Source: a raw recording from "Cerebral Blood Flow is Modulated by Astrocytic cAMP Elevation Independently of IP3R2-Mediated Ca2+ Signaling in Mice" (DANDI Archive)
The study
The authors ask whether a rise in astrocyte cAMP changes the diameter of brain blood vessels, and whether that needs calcium release through the IP3 receptor type 2. In the test mice, cortical astrocytes express bPAC, a bacterial enzyme that makes cAMP under blue light. Other mice serve as comparisons.

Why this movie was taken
It is one of many recordings, not chosen for what it shows, and may be uneventful. It is from the control group for the bPAC mice: a female C57BL/6j mouse, 10 weeks, awake, given a 1 s blue-light pulse. Somatosensory cortex is seen from above with a one-photon macroscope. A red calcium indicator in astrocytes brightens as calcium rises; vessels are dark and single cells are not resolved. Left: fluorescence. Right: smoothed change from the first 14 s (mid-grey none, white brighter, black dimmer; -20% to +20%). The clip runs 0 to 89.4 s in 150 frames, about 0.6 s apart, each averaging 3 raw frames; it is an excerpt of a longer recording. Blue light is on from 14.2 to 15.2 s; the even flash then is light leaking into the camera. Blood volume, movement and bleaching also change brightness; motion and bleaching are not corrected. Scale not recorded; orientation may be rotated or mirrored.

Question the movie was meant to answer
In a control mouse, does the astrocyte calcium signal or the appearance of the vessels change around the blue-light pulse, and if so when and where?

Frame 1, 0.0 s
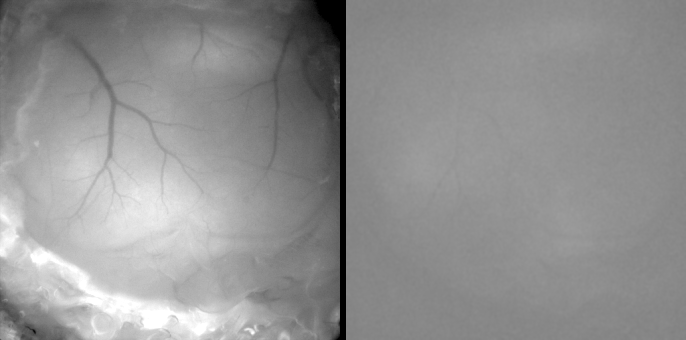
Astrocytes in this awake mouse's somatosensory cortex start slightly above the level they average before the pulse. The change map is lifted almost evenly, by about 3% across the cortex and 4% beside the largest vessel tree's lower branches, but only 1% in the tissue bordering the cortex. Because the reference is an average of the first 14 s, this could be ordinary fluctuation or the tail of an episode that began before the clip; one frame cannot say which.

Astrocytes tile the cortex and wrap its vessels with endfeet. Their calcium rises partly by release from the endoplasmic reticulum through IP3 receptor type 2, often when noradrenaline arrives during arousal or movement. Here many cells, their processes and out-of-focus depth blend into one glow. Over it, branching surface vessels stand out dark because haemoglobin absorbs light; whether each tree is arterial or venous cannot be told from this frame. Arterioles set blood flow by relaxing or contracting their smooth muscle, so dilation should widen or darken a vessel's shadow and dim nearby tissue.

The experiment asks whether astrocyte cAMP drives such changes. This control presumably lacks bPAC, so blue light should not generate cAMP; it tests for effects of light itself, such as heating, arousal or indicator artefact. Faint vessel outlines in the map probably reflect slight brain movement or blood-volume differences, as none of the vessels is obviously changing calibre.

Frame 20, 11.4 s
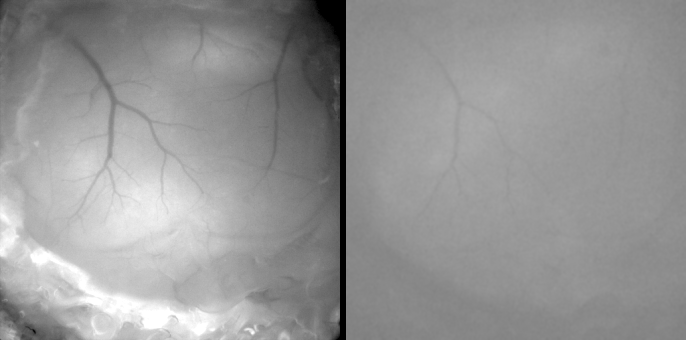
The astrocytes raise their calcium together across the cortex, before any blue light, and the episode is already fading by 11.4 s. Their signal sits 2 to 3% below the baseline average from 1.8 to 7.8 s, climbs from 8.4 s, peaks at about 8% at 10.8 s (about 10% around the largest tree's trunk and beside its lower branches) and is down to about 5% at 11.4 s. A fall to the quiet level follows the raised start, so the first frame probably caught the tail of an earlier rise. So fast and widespread an event fits a spontaneous arousal or movement episode, in which noradrenaline probably reaches many astrocytes at once. In visual cortex, astrocyte calcium follows arousal even in mice that are standing still (PMC10089924). Neither behaviour nor noradrenaline is measured here.

The vessels change too. At 9.0 to 9.6 s the shadows lighten along the large trees together, just before the calcium peak. The image barely shifts, fixed tissue at the window edge stays sharp, and the largest trunk looks about 2% narrower, whereas defocus would widen it. Less blood, perhaps from slight constriction, is therefore the better reading. By 11.4 s the shadow is deeper relative to the surrounding tissue, though the trunk is still brighter than its own baseline; some refilling or dilation fits. The pulse will arrive on an already active background.

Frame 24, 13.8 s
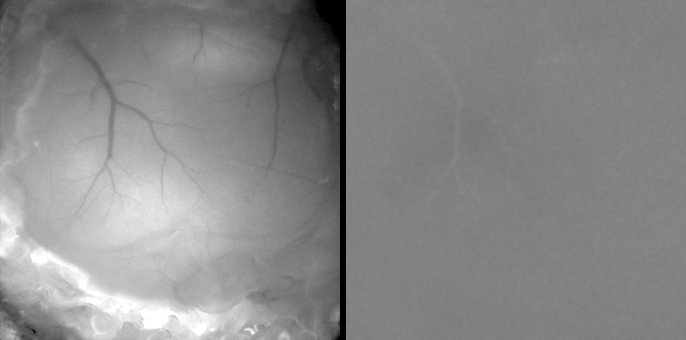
The astrocytes' shared calcium episode ends before the pulse, and a small new upturn starts just before the light. Signal across the cortex falls from about 5% above baseline at 11.4 s to about baseline by 12.6 s and 1.4% below at 13.2 s, then recovers to baseline at 13.8 s. Pumps returning calcium to the endoplasmic reticulum and out of the cell could produce the fall. The whole episode lasts only about 2.5 s at half height, so extra light-absorbing blood may have helped shape it; in other work such haemoglobin effects can rival activity signals (PMC12119086).

The largest vessel tree loses its extra darkness over the same seconds. By 13.8 s its trunk and main branches are slightly lighter than the tissue around them, while tissue beside the trunk is slightly dimmer than the rest of the cortex. Vessels lightening as tissue signal turns upward is also how the 9.6 s rise began, so another small cycle may be starting. Slight narrowing, with blood still filling the local microvessels, is possible, but no calibre change is clear. The blue light is not yet on, so these fluctuations set the background for judging any response.

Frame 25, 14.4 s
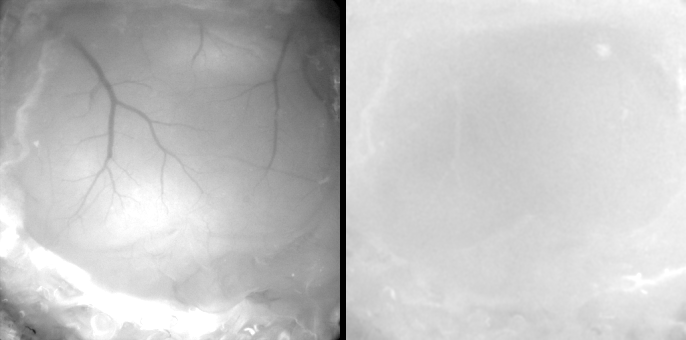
The cortex is now under the blue light, and the astrocytes' calcium cannot be read. The whole field brightens within one frame, including the non-neural tissue and window edge outside the exposed cortex, which astrocyte calcium cannot explain. This is mainly leaked light. The increase is uneven, weakest around the largest vessel tree and strongest at the margin, as expected if scattered blue light adds to a glow that differs from place to place; haemoglobin also absorbs blue light strongly.

The vessels keep the same branching and apparent calibre. The main trunk's faint lightness in the map was already there at 13.8 s, and added light lifts a dark vessel proportionally more, so this is not evidence of constriction.

In a bPAC mouse, astrocytes would start making cAMP now; here they presumably cannot. Some red calcium indicators also brighten under blue light without any calcium rise, so a brief glow left after the pulse would need cautious reading.

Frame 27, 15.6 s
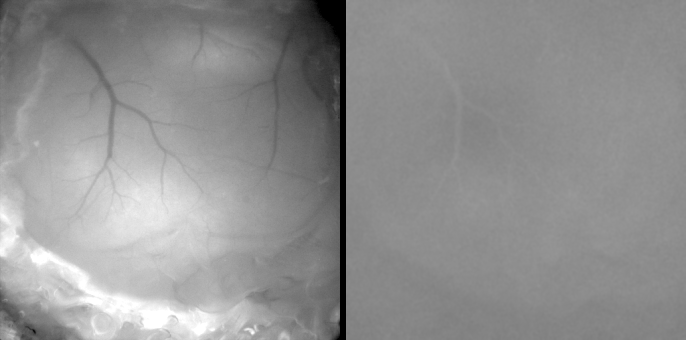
The astrocytes come out of the pulse without a clear calcium response. The leaked light is already weaker at 15.0 s, probably because that frame only partly overlaps the pulse, and is gone by 15.6 s. The cortex is left at most a couple of percent above baseline, within its earlier swings. This argues against a large, immediate calcium release or a strong light-induced indicator glow, but a small contribution from either cannot be excluded, nor can a slower response, since calcium release through IP3 receptors can follow a stimulus by seconds.

The largest vessel tree is again lighter than baseline along its trunk and main branches, with dimmer tissue in the fork beside it. The same pattern was present at 13.8 s, so the light did not start it. The vessels may be continuing to narrow or lose blood after the earlier active episode, while the dim patch could be blood still filling local microvessels. No calibre change is measurable, and a slight focus shift remains possible.

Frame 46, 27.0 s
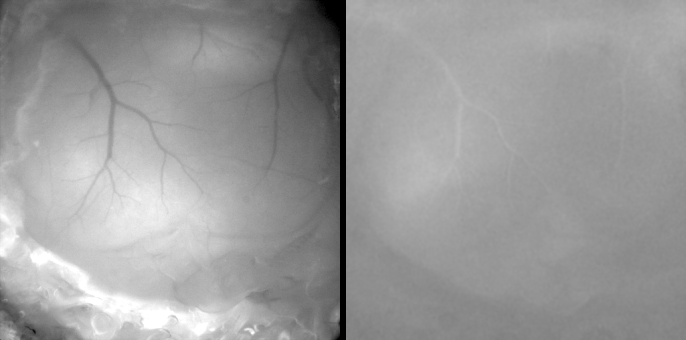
The astrocytes' surroundings show one small rise after the pulse before they settle, then calcium climbs abruptly about 12 s after it. Cortical signal reaches about 3.5% above baseline at 16.2 s, slightly higher than at 15.6 s, and falls below baseline by 17.4 s and to about 3% below by 18.6 s. A fading light-induced glow cannot explain signal that is still rising after the leak has gone. The largest tree was pale at 13.8 s, before the light, stays pale through 16.2 s and turns slightly dark at 17.4 s, as in the 9.6 s cycle. A small spontaneous cycle already under way is therefore likely, though this rise is even across the cortex and a small light effect cannot be excluded.

The cortex stays 1 to 4% low through 25.2 s. Signal climbs from 25.8 s and by 27.0 s is about 5% above baseline, nearly 9% beside the lower branches of the largest vessel tree and little changed in the tissue bordering the cortex. That uneven pattern favours a real calcium rise. Its delay and likeness to the 9.6 s rise suggest another spontaneous arousal episode, probably driven by noradrenaline, rather than a light response; one pulse cannot settle this.

The largest tree is near baseline at 21.6 and 23.4 s and lightens again from 25.2 s, before the calcium rise is clear, so the vessels were not steadily narrowing. Other trees lighten with it by 26.4 s. The brain shifts sideways then by about 5% of the trunk's width, so the mouse may have moved, but such a shift alone would give paired edges rather than uniform paling; less blood fits better.

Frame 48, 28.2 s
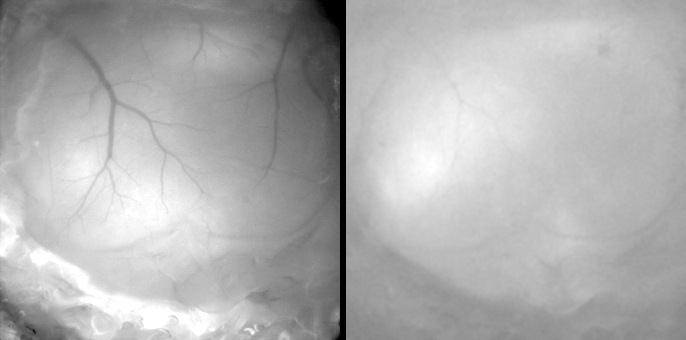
The astrocytes' calcium episode is building steeply into the strongest rise noted so far. In 1.2 s the cortex goes from about 5% to an average of 13% above baseline. The patch beside the lower branches of the largest vessel tree approaches 20%, and strong signal extends up around the trunk. Bordering tissue rises much less, to about 4%, so the change is centred on labelled cortex. Noradrenaline probably acts across the cortex, triggering IP3-driven release from the endoplasmic reticulum; the patch may hold more responsive astrocytes, receive extra local input, or simply have less unlabelled background glow. The delay after the pulse still favours a spontaneous episode.

The largest tree's pale trace fades by 27.6 s, and by 28.2 s its trunk and main branches are slightly darker than the brightening tissue around them, although the trunk itself is also well above its baseline brightness. Early refilling with blood could do this, but so could tissue brightening more than the vessels. The sideways shift seen at 26.4 s has reversed. No calibre change is clear.

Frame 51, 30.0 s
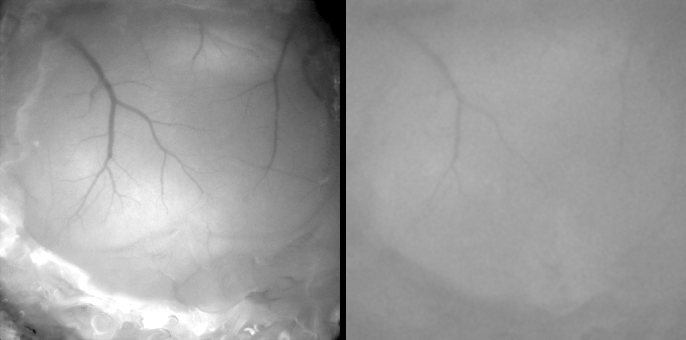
The astrocytes' calcium episode peaks and is now subsiding, while the vessels probably dilate or fill with blood. Cortical signal holds at about 13% above baseline through 28.8 s, then falls to about 5% by 30.0 s. The patch beside the largest tree's lower branches loses most of its lead, so the strong local response was brief. Calcium pumps may explain part of this decline, but about a second is fast for a population of astrocytes; added haemoglobin absorption probably helps dim the tissue.

The largest tree's shadow deepens relative to tissue by 28.8 s and stays deep through 30.0 s, and another large tree joins it faintly. Because this contrast persists while tissue signal more than halves, tissue brightening alone no longer explains it. Over the same seconds the trunk's apparent width grows by about 3% from its slightly narrow state near 27 to 28 s. That is close to the limit of this image, but it fits arousal-linked dilation; in other awake mice, locomotion dilates somatosensory arteries (PMC7556878). The trunk is still brighter than its own baseline. About 15 s after the pulse, this looks like another spontaneous episode.

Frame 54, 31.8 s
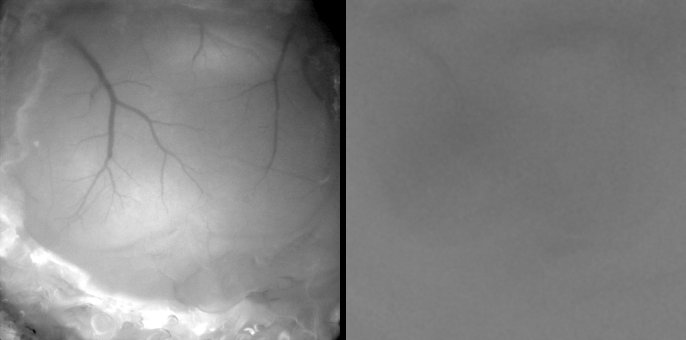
The astrocytes' calcium episode ends, and the cortex probably holds extra blood as it does. Cortical signal falls steadily, from a few percent above baseline at 30.0 s to about baseline by 31.2 s and a few percent below by 31.8 s. Some of that shortfall is simply a return to the quiet level, since the baseline average includes the 9.6 s episode. However, the dimming is deepest in the tissue around the fork of the largest vessel tree and less at the cortical border, which a uniform return to rest would not produce.

The trunk's extra darkness blurs and fades along the branches, leaving only a faint upper trunk by 31.8 s, because the surrounding tissue has dimmed to match it. Surface vessels darkening first and tissue later fits arousal-linked dilation spreading blood into local microvessels, as suspected near 13.8 s, though faster calcium clearance there or a focus shift could contribute. Calibre does not visibly change. This second similar sequence, like the one before the pulse, favours spontaneous activity over a light response.

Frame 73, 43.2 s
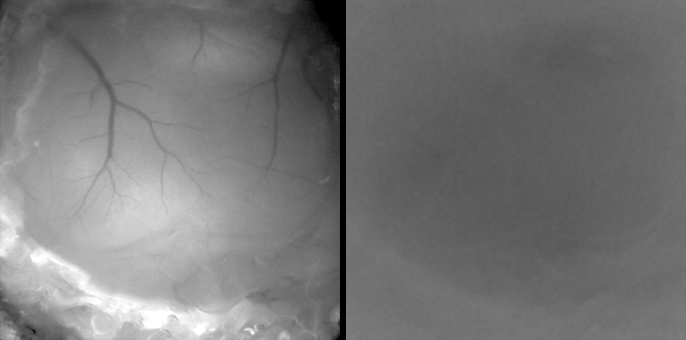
The astrocytes stay quiet for this interval, with no new calcium episode, while blood in the cortex probably fluctuates. Cortical signal does not sink smoothly: it drops from 2% below baseline to nearly 5% below at 33.0 s, recovers to about 2.5% below at 34.8 s, then sinks to its lowest, about 6.5% below, at 40.8 s and holds near 5% at 43.2 s. The bordering tissue follows with about a third of the size. Bleaching would fall steadily, so it can explain only a slow part of this; calcium resting below its active baseline average, and more blood absorbing light, are both likely.

The 33.0 s dip is deepest around the fork of the largest vessel tree, and the trunk's apparent width is then about 4% above its average, the widest in the clip so far. This supports a brief wave of dilation and filling after the calcium episode. The later dimming is broad, with a slightly darker patch beside the tree's lower branches, and lasts too long to belong to that wave.

The largest tree turns paler than its surroundings at 33.6 and 34.2 s as the tissue recovers, blends in near 37 s, pales again by 41.4 s and nearly fades by 43.2 s. Spontaneous vasomotion could alternate like this. Nearly 30 s after the pulse there is no sustained vascular response to light.

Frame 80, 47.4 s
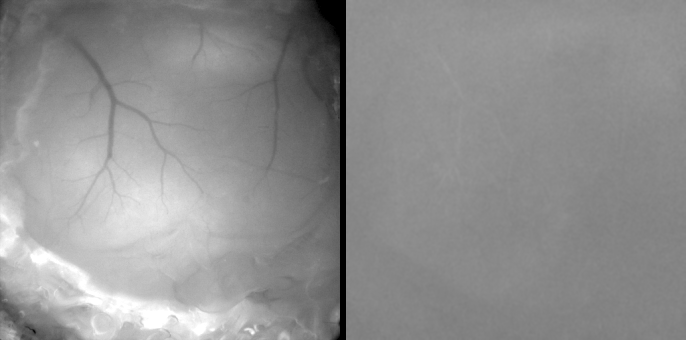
The astrocytes leave their quiet state, probably with a modest calcium rise, but only part of the recovery can be credited to them. Cortical signal climbs from about 5% below baseline at 43.2 s to near baseline by 46.2 s and about 2% above it at 47.4 s. This is slower and more even than the 27 s rise, with no leading patch beside the largest vessel tree. The bordering tissue recovers as well, though less, so a shared blood change probably contributes. Renewed arousal could be starting; over 30 s after the pulse, a light response is unlikely.

The largest tree is paler than tissue from 43.8 to 45.6 s, while the image hardly shifts, so a small loss of blood is the likelier cause of the paling and may account for some of the tissue's early recovery. It blends in by 46.2 s. At 46.8 s its trunk shows paired dark and light edges, the mark of a sideways brain shift of only about 2% of the trunk's width, and at 47.4 s it is faintly pale. The mouse may be starting to move. Calibre is not visibly changed.

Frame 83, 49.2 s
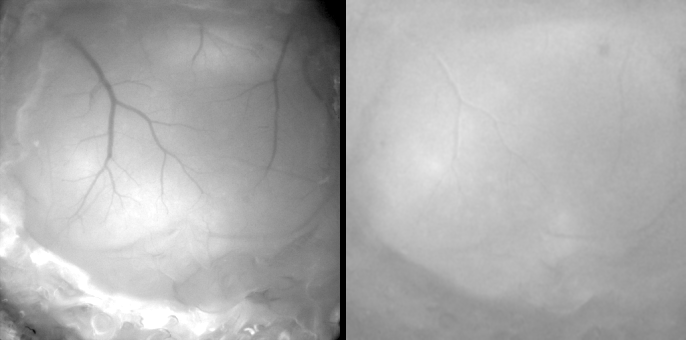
The astrocytes enter a third strong calcium episode, so the slow recovery up to 47.4 s was probably its lead-in. Cortical signal climbs through every frame, from slightly above baseline to roughly 10% above by 49.2 s. The patch beside the largest tree's lower branches is faintly ahead at 48.0 s and clearly strongest at 49.2 s, as in the 27 s episode. Its return suggests a fixed local property, such as more responsive astrocytes, stronger indicator expression or less background glow. The bordering tissue brightens less, which supports real calcium, though its rise shows that something shared contributes.

The largest tree's trunk and branches gain paired light and dark edges by 49.2 s, so the brain has shifted slightly sideways. That fits the mouse moving, with noradrenaline probably driving the astrocytes, but neither is measured. A vessel low in the window and the other large tree look darker than surrounding tissue; early filling or the same shift could explain this, and no calibre change is clear. Episodes before and long after the pulse favour spontaneous activity.

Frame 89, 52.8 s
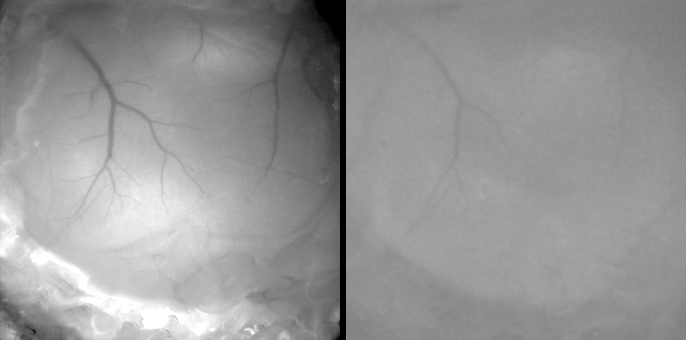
The astrocytes' third calcium episode peaks as the strongest yet, then collapses while the largest vessel tree darkens. Cortical signal climbs to about 15 to 16% above baseline by 50.4 to 51.0 s, with the patch beside the tree's lower branches at or beyond the map's 20% limit and strong signal spreading up around the trunk. By 52.8 s only about 4% remains and the patch has lost its lead. Bordering tissue rises and falls by about a third as much, so the change is centred on labelled cortex and calcium is probably the main contributor, but such a fast fall again suggests that added blood helps dim the tissue.

The tree's paired edges fade by 50.4 s, as the sideways brain shift reverses. Its trunk and branches then emerge from 51.6 s as single dark lines, deepest at 52.2 s and still strong at 52.8 s. Contrast is nearly absent at the calcium peak and grows during the fall, so tissue brightening alone cannot explain it. The trunk's apparent width, a few percent below its average near 49 s, returns to average by 52.8 s. Delayed arousal-linked dilation or filling fits, as at 30 s, though the width change is close to the limit of this image. This repeat favours a spontaneous cycle over a light effect.

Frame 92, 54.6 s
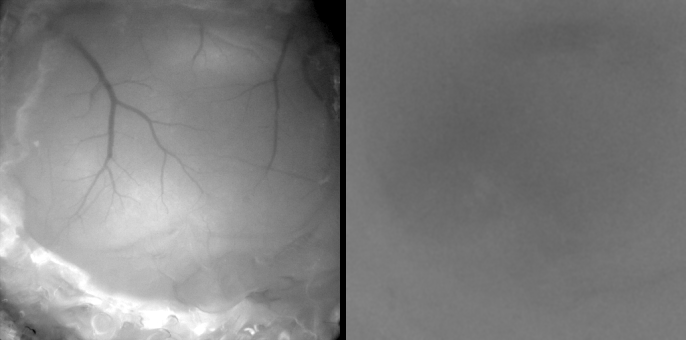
The astrocytes' third calcium episode ends, and the cortex probably carries extra blood as it does. Cortical signal falls from a few percent above baseline to about baseline by 53.4 s, then to roughly 4% below by 54.6 s. The dimming is deepest in the tissue around the fork of the largest vessel tree and shallower at the cortical border. Calcium clearance must contribute, but this uneven undershoot is better explained if haemoglobin in local microvessels is also absorbing light. A small spot between the tree's lower branch groups stays slightly less dim; it lies apart from the patch where the calcium rise was strongest, so it does not mark lingering calcium there.

The tree's dark trace broadens and blurs along the trunk at 53.4 s, loses its branches, and disappears by 54.6 s as tissue dims to match it. The same order occurred at 30 to 31.8 s, which supports surface filling followed by tissue filling. The trunk's apparent width ends about 1% above its average, too small to call dilation on its own. Almost 40 s after the pulse, this repeat looks like another spontaneous cycle, not a light response.

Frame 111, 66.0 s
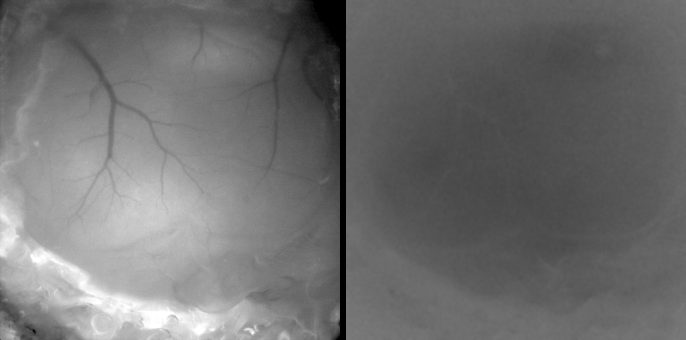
The astrocytes stay quiet after their third episode, and blood volume is probably fluctuating over them. Cortical signal does not sink smoothly: it reaches about 5.5% below baseline at 55.8 s, partly recovers to 3% below at 58.2 s, drops to nearly 8% below by 60.0 s, lifts to 6% below at 64.2 s and falls to about 7.5% below by 66.0 s, lower than the quiet level before the third episode. The bordering tissue dims much less, so a shared drift such as bleaching is unlikely to explain most of it. Low astrocyte calcium and more haemoglobin absorption are both possible.

The largest tree is palest at 57.6 to 58.2 s, joined faintly by the other large tree, and pales again at 61.2 s and 63.6 to 64.2 s. It almost vanishes at 60.0 and 66.0 s, when tissue is very dim. Each paling coincides with tissue being a little less dim than just before, as if vessels and microvessels lose and regain blood together. The image hardly shifts and fixed tissue at the window edge stays sharp, so slow vasomotion fits better than movement or focus. In other awake mice, vasomotion recurs every 4 to 20 s (PMC12361817); the 3 to 4 s spacing here is at or just beyond the fast end of that. Calibre is not visibly changed.

The dimming outlasts the episode by over 10 s, so the undershoot at 54.6 s was not just a brief wave of filling. Nothing here ties it to the pulse.

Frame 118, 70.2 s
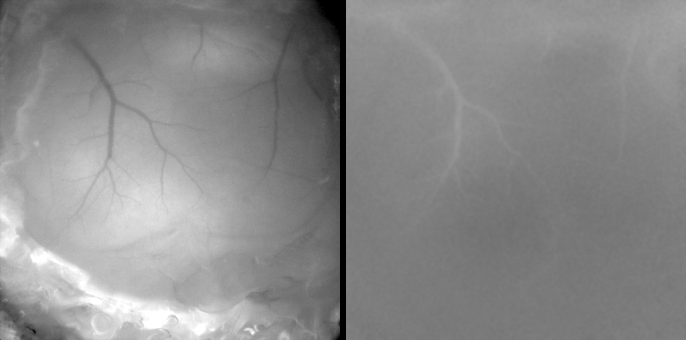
The cortex abruptly leaves its dim state, but blood loss probably drives much of this change, with astrocyte calcium perhaps starting to rise. Cortical signal stays low through 68.4 s, edges up by 69.0 s, then climbs from about 5% below baseline to near baseline by 70.2 s. Unlike the strong calcium episodes, the tissue among the largest tree's lower branches does not lead; it remains slightly below baseline, while the upper cortex and its margin brighten most.

The largest tree pales by 67.2 s and fades a little by 68.4 s. Its trunk then lightens strongly from 69.6 s, standing about 3.5% above baseline at 70.2 s, and the other trees join faintly. Less haemoglobin in the vessels would do this, as in arousal-related constriction. Defocus is a poor alternative: the image hardly shifts, and the trunk's apparent width is about 2 to 4% below its average, whereas defocus would widen a shadow as it pales. In other awake mice, large draining veins lose blood at the onset of locomotion before pial vessels fill (PMC11931294), so early blood loss need not be arterial. Similar paling came just before or with the earlier rises, so another spontaneous episode may be beginning, about 55 s after the pulse.

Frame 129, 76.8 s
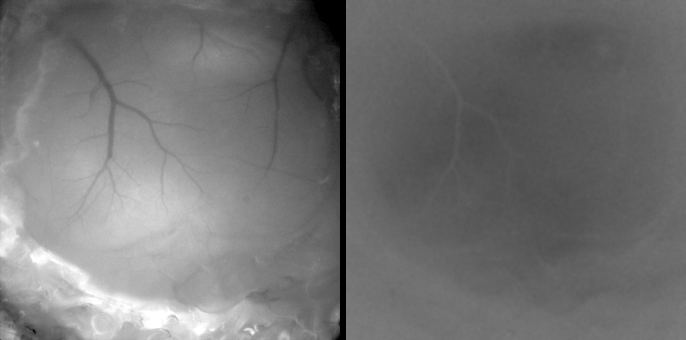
The astrocytes do fire a fourth calcium episode, as suspected at 70.2 s, but it is shorter and weaker than the third. Cortical signal rises from near baseline to a peak of about 7% above it at 72.0 s, reaching about 10% around the largest tree's trunk and fork and beside its lower branches, while bordering tissue brightens to only 1 to 2%. By 72.6 s, as the signal falls, it lasts longest among the lower branches, where it lingers at 73.2 s. Calcium may outlast the rest there, or blood may dim the trunk region first.

The largest tree's pale trace is nearly gone by 71.4 s, and its trunk becomes a faint dark line from 72.6 s, deepest at 73.8 s, as tissue dims. Arousal-linked filling after brief constriction fits: the trunk's apparent width recovers over these seconds from about 2% below its average to 1% above it, while the image hardly shifts. Tissue then sinks to about 6.5% below baseline by 76.8 s, deepest around the fork, and the tree re-emerges paler than tissue because it has dimmed less. This fourth cycle, nearly a minute after the pulse, again looks spontaneous.

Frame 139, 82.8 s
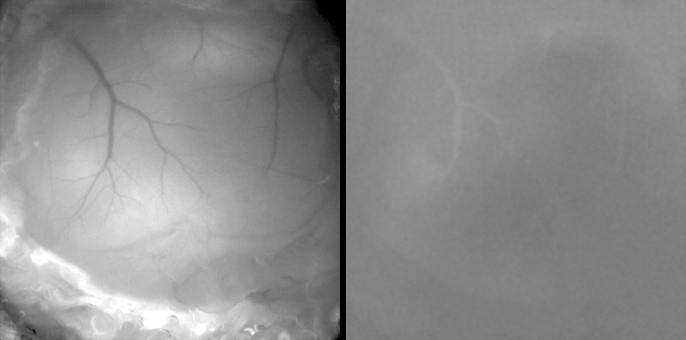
The astrocytes probably begin a fifth calcium episode, and the largest vessel tree again pales before it. Cortical signal sinks to nearly 8% below baseline by 79.8 s, where the tree is only faintly pale, then recovers to about 5% below by 81.6 s, most at the upper margin. By 82.8 s it is about 1% above baseline, and 3 to 4% above beside the lower trunk of the largest tree, close to the patch that led the strong episodes. Bordering tissue rises too, but less, so calcium probably contributes alongside something shared.

The tree's trunk and fine branches turn clearly pale at 81.0 s, joined by the other two trees, while tissue is still dim. The brain shifts sideways in that frame by about 4% of the trunk's width, so the mouse may have moved, but the shift is gone by 81.6 s while the paling stays. At 82.8 s the trunk is still pale as the lower branches blend into brightening tissue. Brief arousal-linked constriction or blood loss fits this order, as near 70 s, and the trunk's apparent width is again about 2% below its average. The episodes recur irregularly, and this one comes over a minute after the pulse, so it too looks spontaneous.

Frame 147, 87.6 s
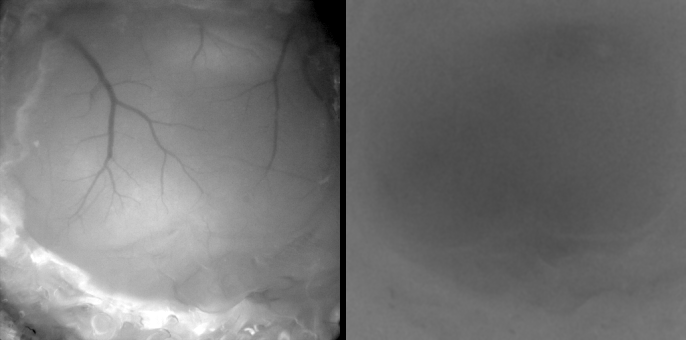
The astrocytes' fifth calcium episode is probably real, and it is followed by the same vessel and tissue sequence as before. Cortical signal reaches less than 3% above baseline at 83.4 s, about 5% in the familiar patch beside the largest tree's lower branches, while bordering tissue barely rises. It looks weak partly because it starts from a lower level: from its own trough it climbs about 10 percentage points, as much as the first episode. By 84.6 s it is already slightly below baseline.

The tree's pale trace nearly fades by 84.0 s, and its trunk and lower branches become thin dark lines at 84.6 s, blurring at 85.2 s and gone by 85.8 s. Tissue sinks to about 7% below baseline by 87.6 s, nearly 8% around the fork and much shallower at the border. Surface filling followed by microvascular filling fits again, with low calcium contributing. The tree pales again at 86.4 s and less at 87.0 s, so vasomotion still overlies this sequence.

No calibre change is visible. With similar cycles before and long after the pulse, this control shows no clear light-locked calcium or vascular response, though one trial cannot exclude a small one.

